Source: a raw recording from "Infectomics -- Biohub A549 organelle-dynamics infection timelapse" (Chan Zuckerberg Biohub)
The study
The archive films live A549 human lung adenocarcinoma cells carrying fluorescent reporters, in 3D over time on Mantis, a label-free and light-sheet microscope, to follow organelles with and without virus. With this marker there are 45 dengue fields (five wells) and 9 uninfected control fields (one well). Fields of one well can overlap, so they are not independent replicates.

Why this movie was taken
It is one field of the dengue set (MOI 5), not chosen for what it shows. Left, fluorescence: green is TOMM20 (mitochondria), magenta is pAL40, a viral infection reporter. From general knowledge, not the record, flavivirus sensors of this kind are anchored in the endoplasmic reticulum and move into the nucleus once the viral protease cuts them. Right, label-free phase of the same field, one plane. 67 frames, 30 min apart, 4 to 37 h after infection (taking the archive's hours post perturbation as the first frame); 0.227 µm per pixel. Fluorescence is a projection that may not span the whole cell depth, with gamma 0.7 and fixed contrast; the brightest parts can saturate. Bleaching, drift and focus are uncorrected.

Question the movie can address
Do reporter location, mitochondria and cell appearance change over this period, and if so when and in which cells?

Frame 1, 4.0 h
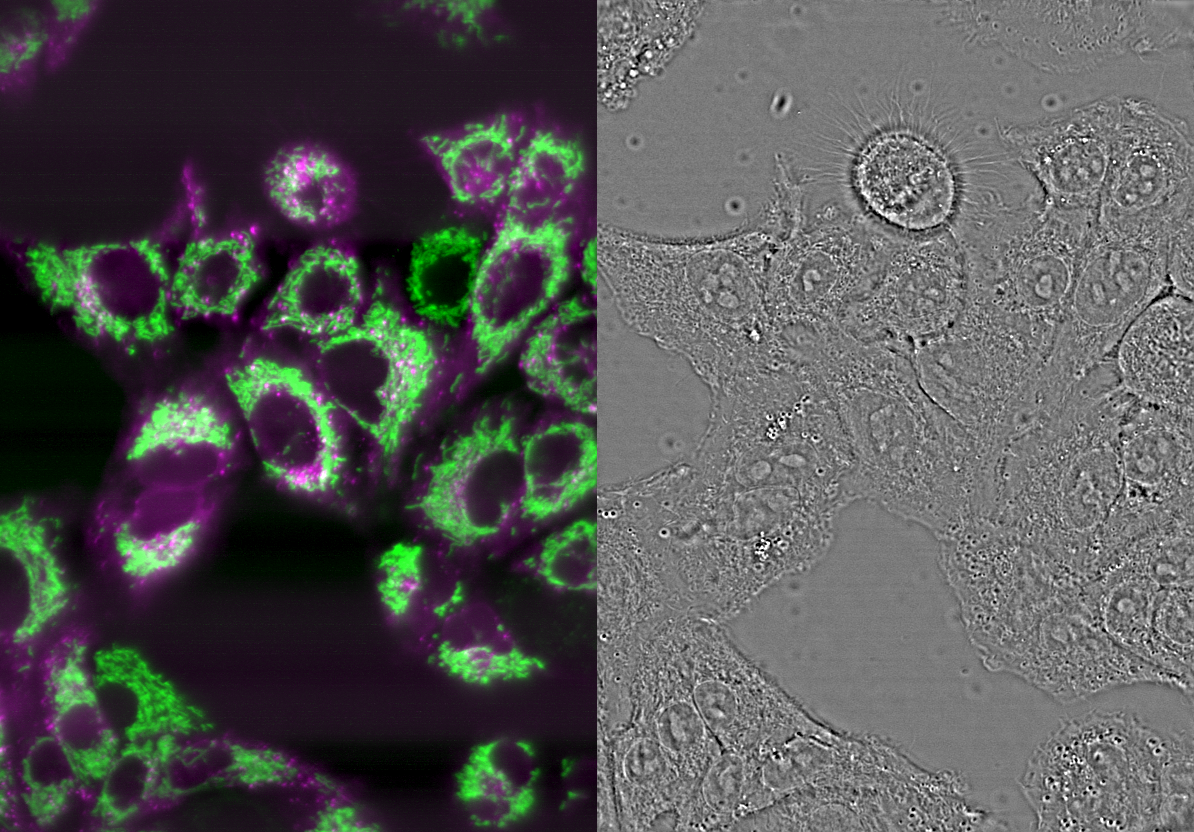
These A549 lung epithelial cells are at an early stage of possible dengue infection, and most still look like healthy, spreading cells. Dengue enters by endocytosis, and its RNA is translated at the endoplasmic reticulum (ER), where the viral protease NS2B-NS3 cuts the polyprotein and the replication compartments form. If pAL40 works like other flavivirus sensors, that protease would free it from the ER to enter the nucleus. TOMM20 marks the mitochondrial outer membrane; in other studies, dengue has been reported to alter mitochondrial shape and dampen antiviral signalling there.

At 4 h, pAL40 lies mostly in cytoplasmic haze and in puncta among the mitochondria, with most nuclei dim, so there is no clear sign of protease activity. Two closely apposed nuclei, with mitochondria packed at their outer sides, carry a more visible haze; they may share one binucleate cell or belong to new daughters, and out-of-focus cytoplasm could contribute. At least one cell has TOMM20 but almost no pAL40, so it could not report infection. Mitochondria form dense filamentous networks around nuclei. The cells adhere in flat islands with clear nucleoli, while a rounded cell held by retraction fibres is probably in mitosis. Infection therefore cannot yet be assigned to any cell.

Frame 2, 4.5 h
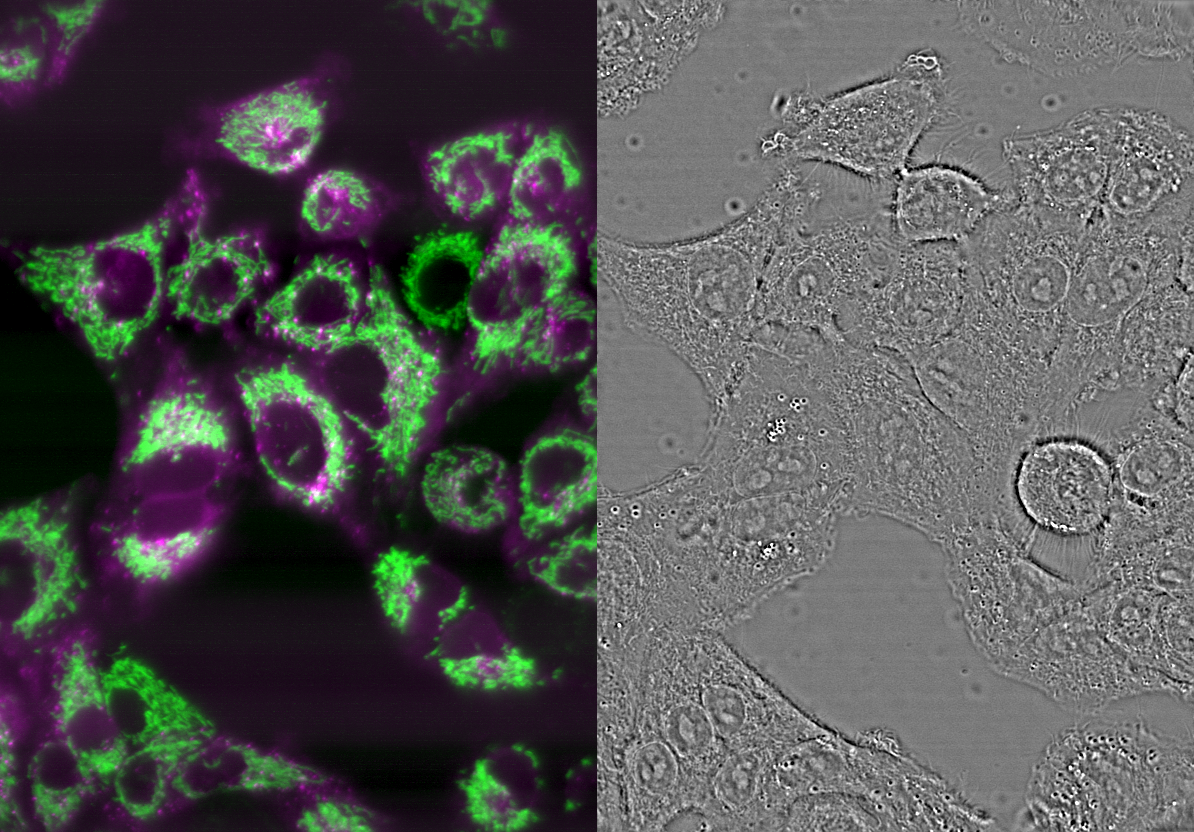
The cell population is still cycling. The rounded cell has been replaced by two smaller neighbouring cells, so it has almost certainly completed division between frames, supporting the earlier reading of mitosis. One daughter has already flattened into an angular shape with new protrusions, while the other is still compact. Both inherited TOMM20-marked mitochondria and pAL40. In the larger daughter, the mitochondria radiate from a pAL40-rich focus, probably around the microtubule-organising centre as the interphase layout re-forms.

On the other side of the island, a previously flat cell has rounded up and its mitochondria have loosened into a shell around a dark centre. It is probably entering mitosis, though rounding before detachment or death could look similar.

Elsewhere, pAL40 remains mainly cytoplasmic and punctate, and the apposed pair keeps the same haze, so there is no new sign of protease cleavage. Division also complicates the readout, because nuclear envelope breakdown can redistribute reporter without infection.

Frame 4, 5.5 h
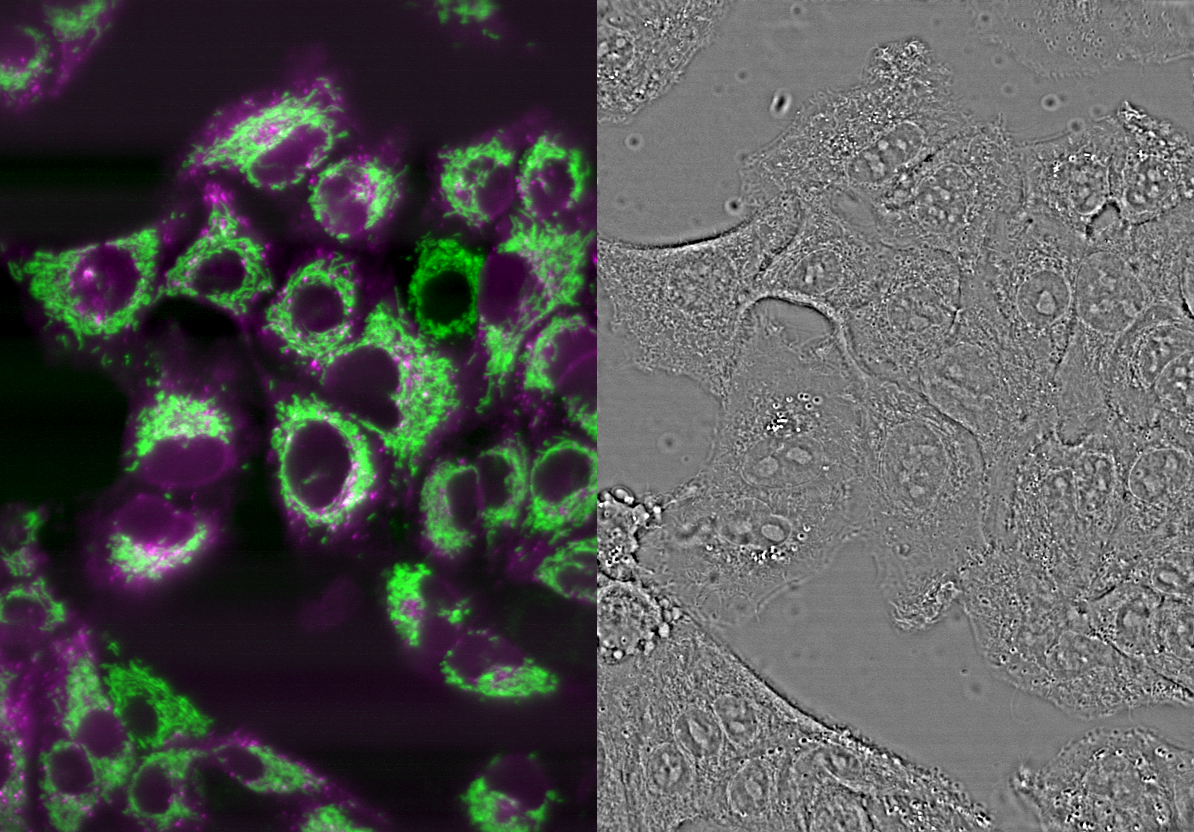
Division continues to shape this cell population more than any visible viral effect. The cell that rounded at 4.5 h has split and re-spread as two adjoining, flat daughters, confirming that it was in mitosis. Their mitochondria lie mainly on the sides facing away from each other. At the island's edge another cell has rounded and become two blebbing bodies within the hour. This is probably cytokinesis, where actomyosin pressure drives blebs, although apoptosis is possible until they re-spread.

The apposed, hazy nuclei have moved apart, each with its mitochondria on the outer side, which favours separate sister cells over one binucleate cell. Their neighbours are pulling away too, leaving a taut concave edge where contact was lost.

The earlier compact daughter has flattened, and its pAL40 has spread from a concentrated patch. Haze over daughter nuclei could reflect post-mitotic mixing or overlying ER, so it does not establish protease cleavage. Mitochondria in non-dividing cells remain filamentous.

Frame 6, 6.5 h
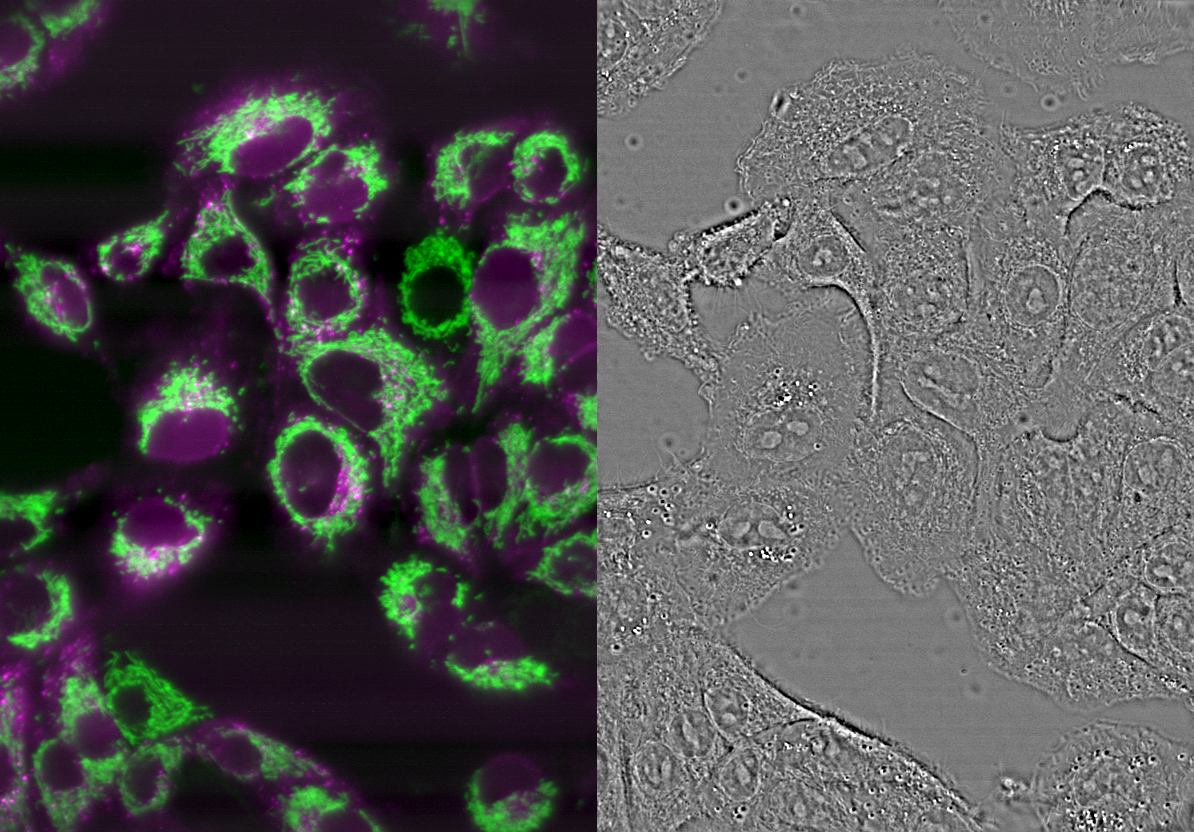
Another cell at the island's edge has gone from flat to divided within the hour. It rounded, stayed tethered to its neighbour, and surrounded itself with retraction fibres while its mitochondria broke into short pieces around a dark spindle or chromosome region. It then split into two unequal-looking, spreading daughters, both carrying TOMM20-marked mitochondria and pAL40. Rounding left a gap in the island, and the neighbour now spans it with a taut concave edge, probably under actomyosin tension.

The two blebbing bodies have flattened and spread, so they were daughters finishing cytokinesis, not apoptotic cells.

In the separated sister pair, pAL40 haze fills the nuclear outlines evenly, and some other nuclei look similarly filled. The match makes cytoplasmic haze alone less likely. But the pair has looked this way since 4 h, so it may be baseline nuclear reporter, or reporter trapped after mitosis, rather than new NS2B-NS3 cleavage. Interphase mitochondria remain largely networked, with no clear dengue effect.

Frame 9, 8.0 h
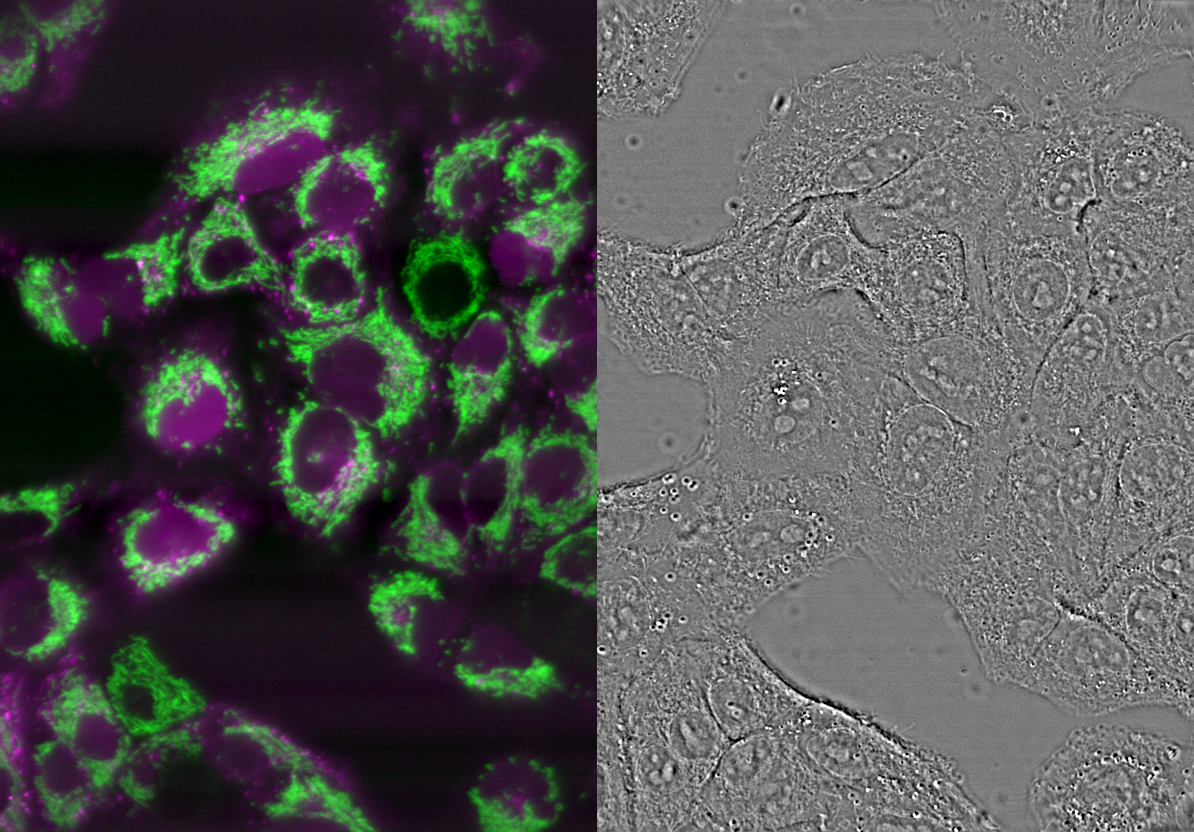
Mitosis gives a useful test of nuclear pAL40 here. The large cell beside the reporter-negative cell already had a pAL40-filled nucleus at 6.5 h. By 7.0 h it had rounded, dispersing its mitochondria as short pieces and spreading its pAL40, as expected once the nuclear envelope opens. It had divided by 7.5 h, and at 8.0 h both flattened daughters show pAL40-filled nuclei beside re-clustered mitochondria. Nuclear filling can therefore precede division and return within about an hour afterwards, probably by import of soluble reporter, though trapping during envelope reassembly remains possible. Neither route requires new NS2B-NS3 cleavage.

The unequal daughters have spread, and their nuclei now fill too, while their island closes its gap and the taut edge relaxes. The older sister pair keeps strong nuclear pAL40, and the upper sister's has risen by about 40% since 6.5 h without a division. Their mitochondria now wrap further around the nuclei, so the one-sided post-division layout is fading. The reporter-negative cell's nucleus stays dark, arguing against general background. No nucleus yet stands far above its own cytoplasm, so the rise may be the first protease release but is not yet a clear dengue effect.

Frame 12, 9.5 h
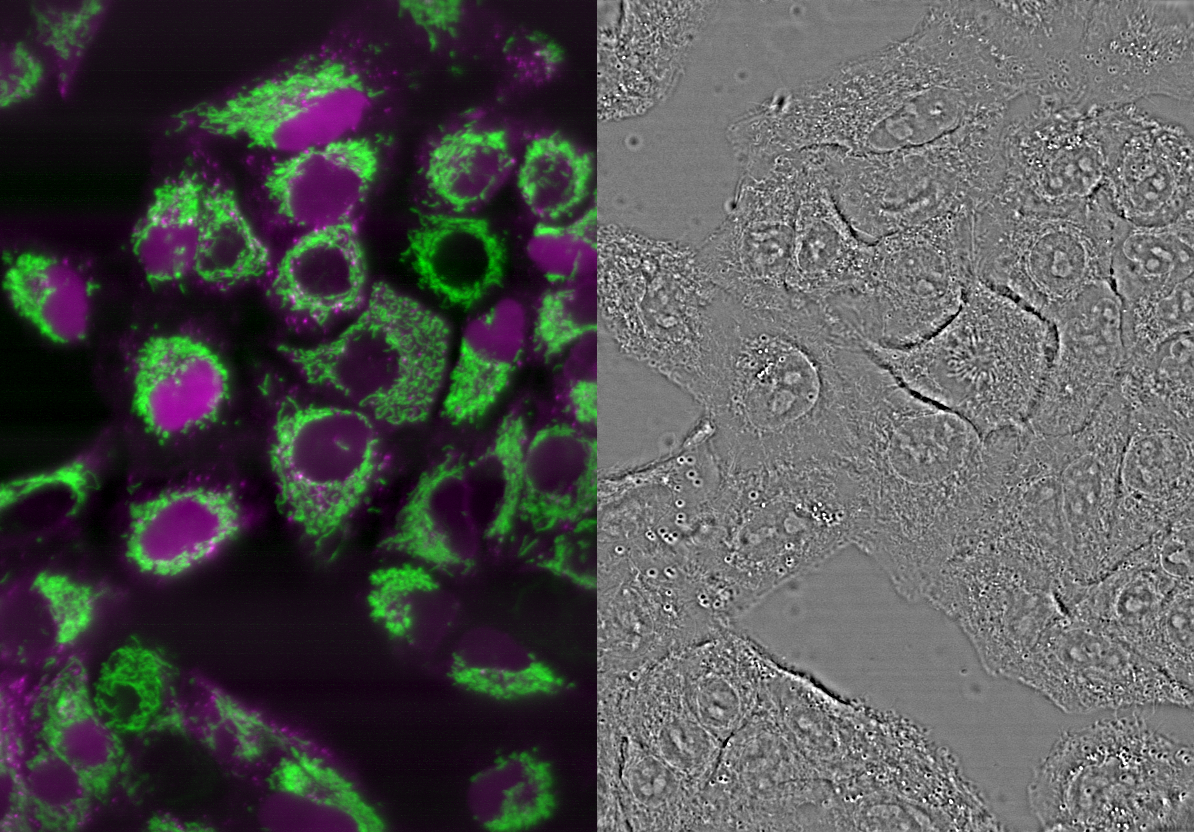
The large central cell enters mitosis between 9.0 and 9.5 h. Its nucleus was still filled with pAL40 at 9.0 h. By 9.5 h that filling has largely gone, phase shows a rosette of condensed chromosomes typical of prometaphase, and the mitochondria have scattered as short, separate pieces. In other cells CDK1 drives this fission through Drp1. The cell retracts from its neighbours along strongly contrasted edges but stays anchored at its corners, so rounding has only begun. Loss of nuclear reporter here fits envelope breakdown rather than a viral effect.

In several interphase cells, nuclear pAL40 brightens gradually, most clearly in the older sister pair and the elongated cell at the island's upper edge. About three nuclei now stand well above their surroundings, against none at 8.5 h. Other nuclei remain dim and the reporter-negative nucleus stays dark, so a general gain in signal is unlikely. A rise without a new division weakens simple post-mitotic trapping, and uninfected fields show no such rise. Protease release is therefore the likeliest cause, and in other dengue-infected cells a similar ER-anchored sensor also starts to move at about 8 h (PMC9640912). The mitochondria of these cells remain largely networked.

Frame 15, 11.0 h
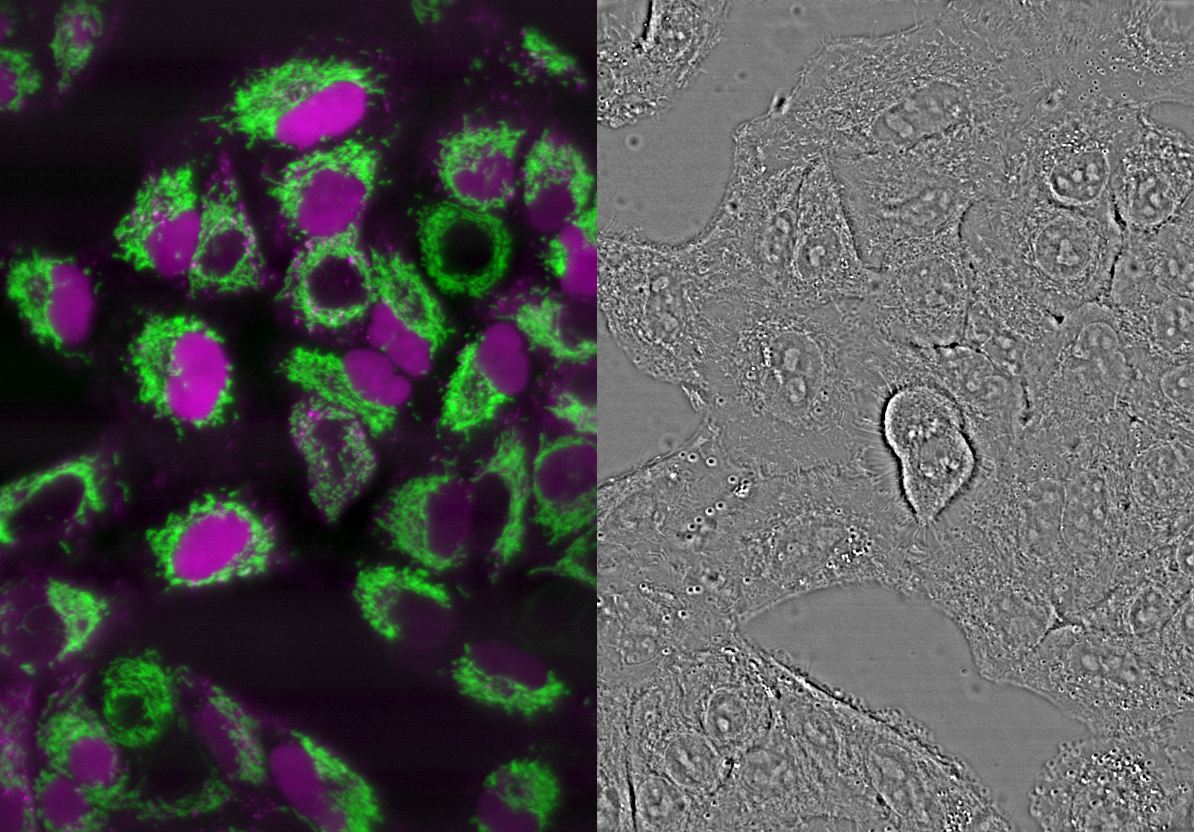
Nuclear filling with pAL40 now spreads through the layer, while cells go on dividing. About ten nuclei stand well above their surroundings, against three at 9.5 h. The older sister pair and the upper-edge cell keep gaining nuclear pAL40 without dividing, while a nearby ring-shaped mitochondrial network still encloses a dim nucleus. Uninfected fields gain almost no filled nuclei over the same hours, so NS2B-NS3 release explains the gain better than reporter expression or import alone.

The central prometaphase cell completes division by 10.0 h, and its daughters then rebuild their nuclear compartment. At 10.0 h both are compact, with modest pAL40 in small nuclear regions under overlying mitochondria. By 10.5 h pAL40 fills larger, lobed nuclei, with mitochondria on their outward sides. This delay favours import of soluble reporter after envelope reassembly over trapping alone, though nuclear expansion and flattening may add to it.

The cell just below is still flat with a filled nucleus at 10.5 h. By 11.0 h it has rounded into a waisted body, lost that filling and broken its mitochondria into short pieces, so it is probably in anaphase or early cytokinesis. Interphase mitochondria remain networked, and no cell looks cytopathic.

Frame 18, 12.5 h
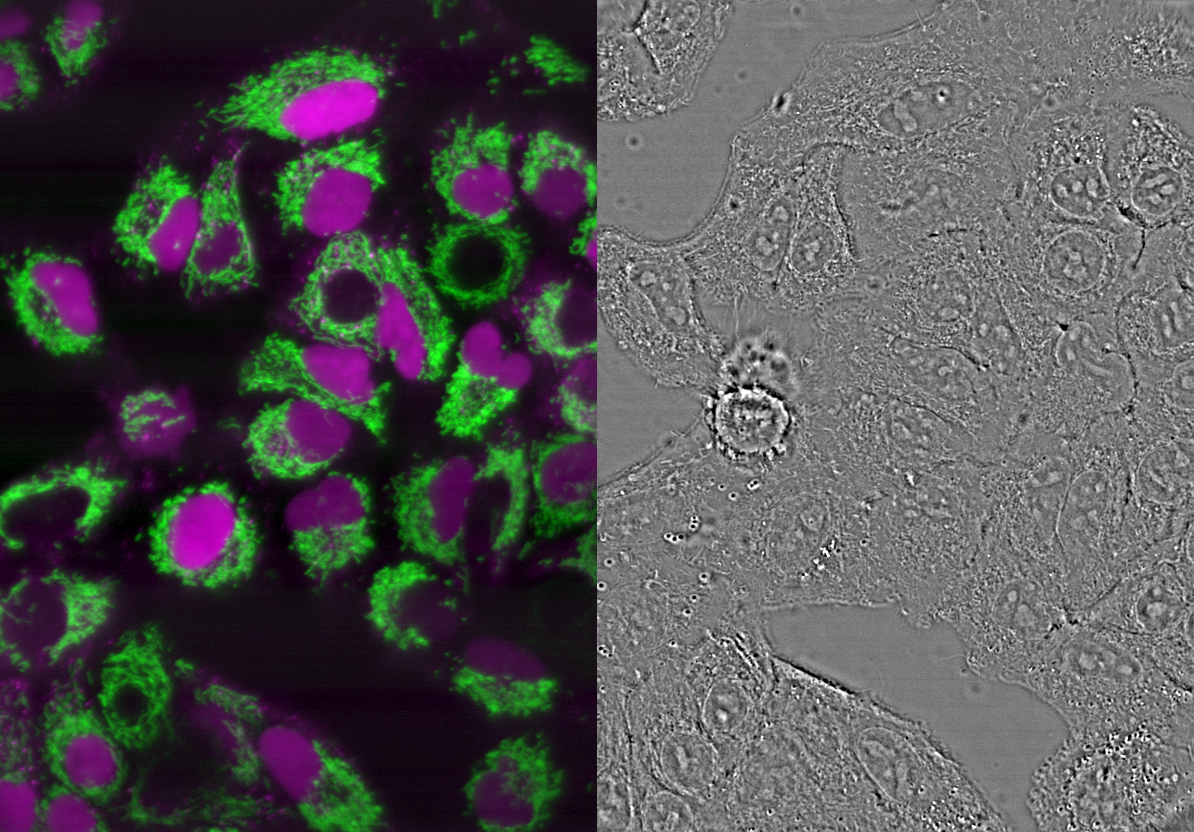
The older sister pair, until now alike in strong nuclear pAL40, has parted ways. The upper sister is still flat with a filled nucleus at 12.0 h, but by 12.5 h it has collapsed into a small, rough-edged body. Its pAL40 is dim and diffuse, and only sparse mitochondrial strands remain in view. A blurred, granular mass beside it has no matching fluorescence. Mitotic rounding with envelope breakdown could explain this, partly lifted out of the imaged depth, but the ragged contour and lost signal also fit blebbing death with reporter leakage. Whether it yields daughters will decide. Its sister stays flat, with very strong nuclear pAL40 and intact mitochondria.

The waisted cell did divide: two daughters were separate by 11.5 h, and their nuclei then filled with pAL40 as mitochondrial pieces rejoined into networks, repeating the post-mitotic import pattern.

Across the layer, clearly filled nuclei rise from about 10 to 17 since 11.0 h, mostly in cells that did not divide in that time. The ring-network nucleus stays dim and the reporter-negative nucleus dark, so timing differs between cells. Uninfected fields show at most one or two such nuclei, which fits NS2B-NS3 activity in most of this layer rather than a shared drift in signal.

